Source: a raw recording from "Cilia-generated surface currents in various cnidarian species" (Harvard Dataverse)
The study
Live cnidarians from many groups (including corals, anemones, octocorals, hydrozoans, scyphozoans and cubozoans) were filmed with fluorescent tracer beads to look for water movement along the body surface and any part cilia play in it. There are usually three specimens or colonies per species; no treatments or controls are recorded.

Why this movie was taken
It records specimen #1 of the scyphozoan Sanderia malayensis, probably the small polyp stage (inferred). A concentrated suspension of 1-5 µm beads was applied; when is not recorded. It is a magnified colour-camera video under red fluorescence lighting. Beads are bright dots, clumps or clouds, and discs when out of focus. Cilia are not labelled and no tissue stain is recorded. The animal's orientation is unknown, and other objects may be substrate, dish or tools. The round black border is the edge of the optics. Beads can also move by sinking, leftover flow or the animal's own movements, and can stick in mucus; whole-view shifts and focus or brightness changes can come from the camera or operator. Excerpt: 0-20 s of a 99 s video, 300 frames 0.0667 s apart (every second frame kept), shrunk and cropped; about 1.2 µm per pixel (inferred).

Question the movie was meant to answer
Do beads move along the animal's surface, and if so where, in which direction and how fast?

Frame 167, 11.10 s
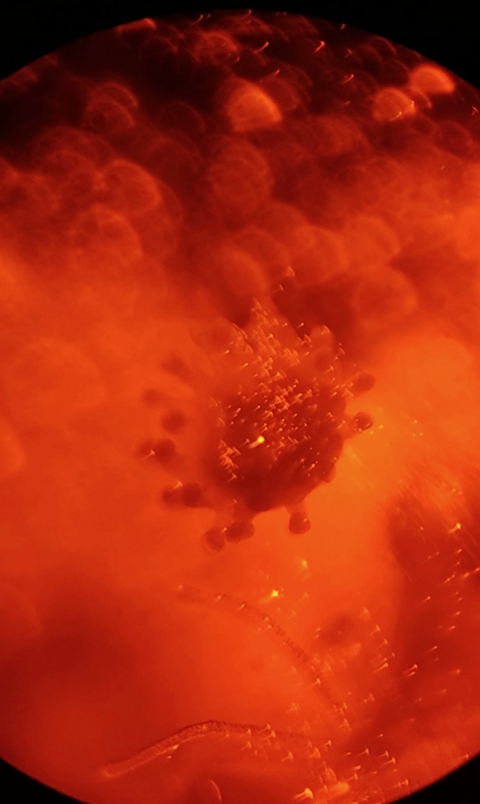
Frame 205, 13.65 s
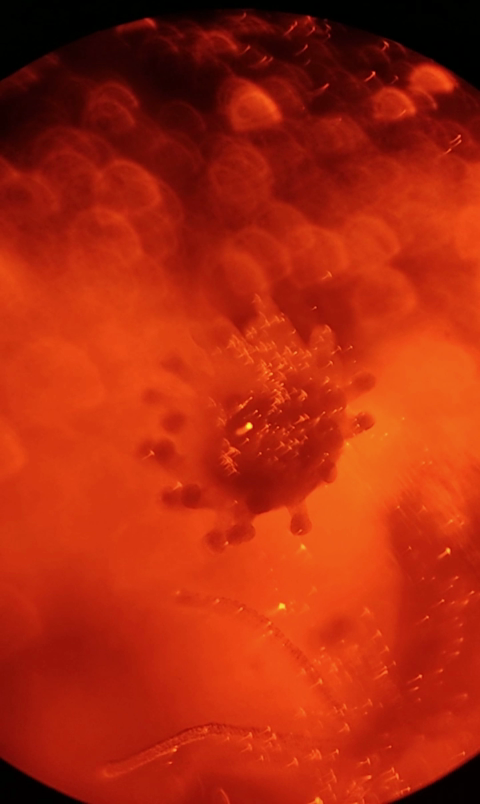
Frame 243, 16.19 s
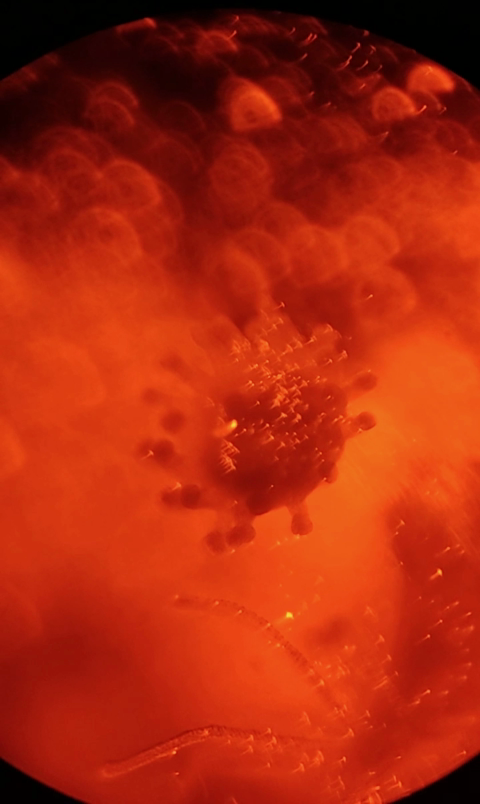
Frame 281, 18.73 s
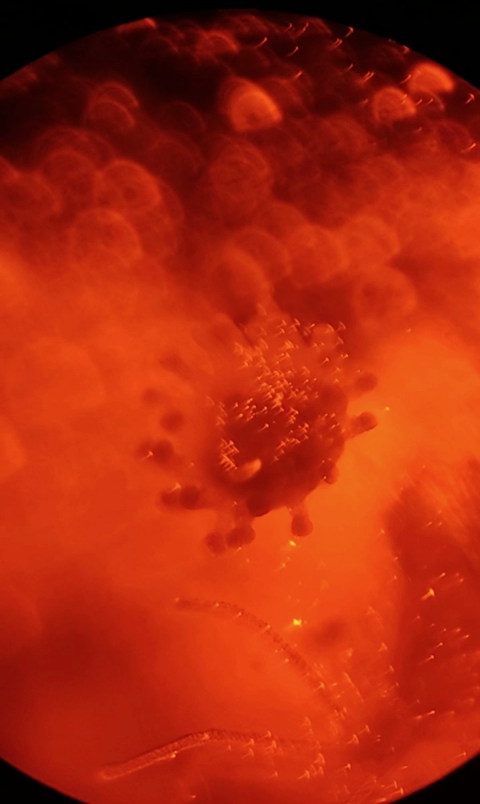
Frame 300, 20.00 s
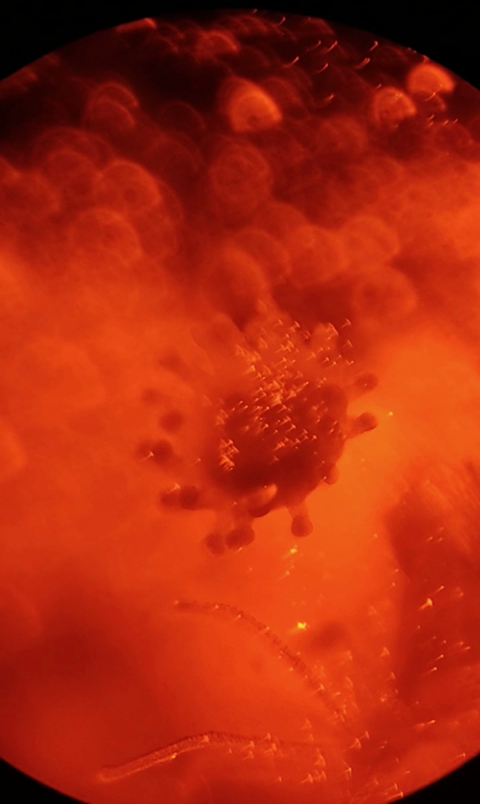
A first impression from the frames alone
Surface streams converge on mid-body while an outward layer leaves over the strand-facing margin: possible upwelling cell. Seen: sharp beads run inward from the side-knob margin and from the far half toward the middle, while blurred beads and the freed clump run outward across the lower body. One clump visibly passes from the first path to the second. Established: water converging in one plane must leave that plane. Inference: the mid-body may be where water lifts off or is turned by the oral region, so one small animal would both draw water along its epithelium and expel it above or below. The notes describe two layers but not the convergence that would require them. Bead depth is unmeasured, so which layer touches tissue is unknown.

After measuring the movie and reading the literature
Jellyfish polyp water stream turns back on itself
In one jellyfish polyp, a bright clump and a few beads carried across the body turned around near one edge, went out of focus and travelled back, as if the current there folds into a local loop.

The proposed mid-body upwelling is not supported: depth was not measured, the mouth was not located, cilia were not blocked, and turning occurs elsewhere. What survives is narrower.

In frames 197-300 of one Sanderia polyp, two bead streams cross over the body. Sharp beads run up and left across the dark disc at about 15 µm/s (69 tracks); others run down and right (45 tracks), and blurred beads move outward on 3 of 3 test lines at 18-29 µm/s, though one line is weak. In the far half, 101 tracks drift toward the middle. The view is still.

The streams exchange particles. One bright clump travels with the inward stream, turns near the left edge of the disc and leaves with the outward one, spreading about threefold and dimming. Ten tracks reverse; 9 of 10 do so in one small zone, which holds only 23% of the places where identity swaps could arise, and 9 of 10 lose sharpness, against 14 of 36 inward tracks that do not turn. Four stuck beads stay sharp. Crops secure only three turns of six shown: the clump and two small beads.

Several measurements went against a wider claim. Mid-body convergence of one layer could not be shown. Inward and outward sharp tracks do not differ in sharpness. In frames 1-117, reversing tracks were mostly elsewhere and only 4 of 8 lost sharpness; specimens 2 and 3 gave 2 of 4 and 4 of 7. The focal plane differed between windows, so these absences are not decisive, but the turn with blur stands in 1 of 3 specimens.

A single-plane projection overlays different depths, so it can create apparent convergence; it cannot make the clump reverse. The 20 s excerpt cannot show whether the loop lasts.

I favour a local recirculating eddy (about 0.55). A loop lay beside this polyp earlier and a strong in-plane eddy beside specimen 3; specimen 2's curl is weak. The main rival is a broad current in the same direction picking beads up (about 0.30). Ciliary drive and the direction of depth change are inferred.

The source paper, PMC13111671, reports foot-to-tentacle-and-mouth currents in these polyps; passages read mention no return flow, but its figures could not be viewed. Ciliary vortices are established for Porites, with arrest controls (PMC7200650), and for black corals (PMC13319206). What remains is a possible scyphozoan case of a known kind, needing several focal planes and a cilia block.

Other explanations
(a) Surface stream meeting a background or residual current that runs down-right, which picks beads up. For: the upper-right field moves the same way; flow right of the body looked different in frames 1-117; turning did not repeat across windows. Against: turns are confined to one edge zone. About 0.30.
(b) Mid-body, mouth-driven upwelling, as first proposed. For: streams enter from the far half and from the right. Against: turns lie at the left edge of the disc; convergence not shown; mouth not located. About 0.07.
(c) Two unrelated layers without exchange; turns are identity swaps. For: only 3 of 6 cropped turns are secure. Against: the clump is unmistakable; turn zone holds just 23% of swap opportunities. About 0.05.
(d) Camera drift or refocus, or the clump breaking up rather than defocusing. Against drift: shift 0.3 px or less, stuck beads stay sharp. Break-up of the clump is not excluded, but the two small beads blur too. About 0.03.

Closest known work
Nearest on the mechanism: PMC7200650 (opened, passages): Porites, light-sheet PIV, cilia-made vortices 200-500 µm across with flow toward and away from tissue, absent when cilia are arrested. Same kind; different animal, and with the side view and cilia control lacking here.
PMC13111671 (opened, sections): same animals and data; surface stream reported, no return flow in the passages read.
PMC13319206 (opened, passages): black-coral polyps, flow toward the mouth then to tentacles, vortices between polyps; same kind, anthozoan.
PMC10038146 (not opened, abstract only): recirculation downstream of gorgonians in ambient flow; different cause.
Left as new: only the possible occurrence over a scyphozoan polyp, in 1 of 3 specimens.

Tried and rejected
Mid-body as turning place: rejected. Divergence as proof of upwelling: not usable with two superposed streams. Inward/outward sharpness difference: not significant. Repetition of turn-with-blur in frames 1-117 and specimens 2 and 3: not found. Specimen 2 eddy: weak. Large-blob tracker: mostly jitter except the clump, replaced by kymographs. Drift and refocus: rejected. Searches 10, 21, 30 and 31 gave no closer scyphozoan-polyp flow paper than the source.

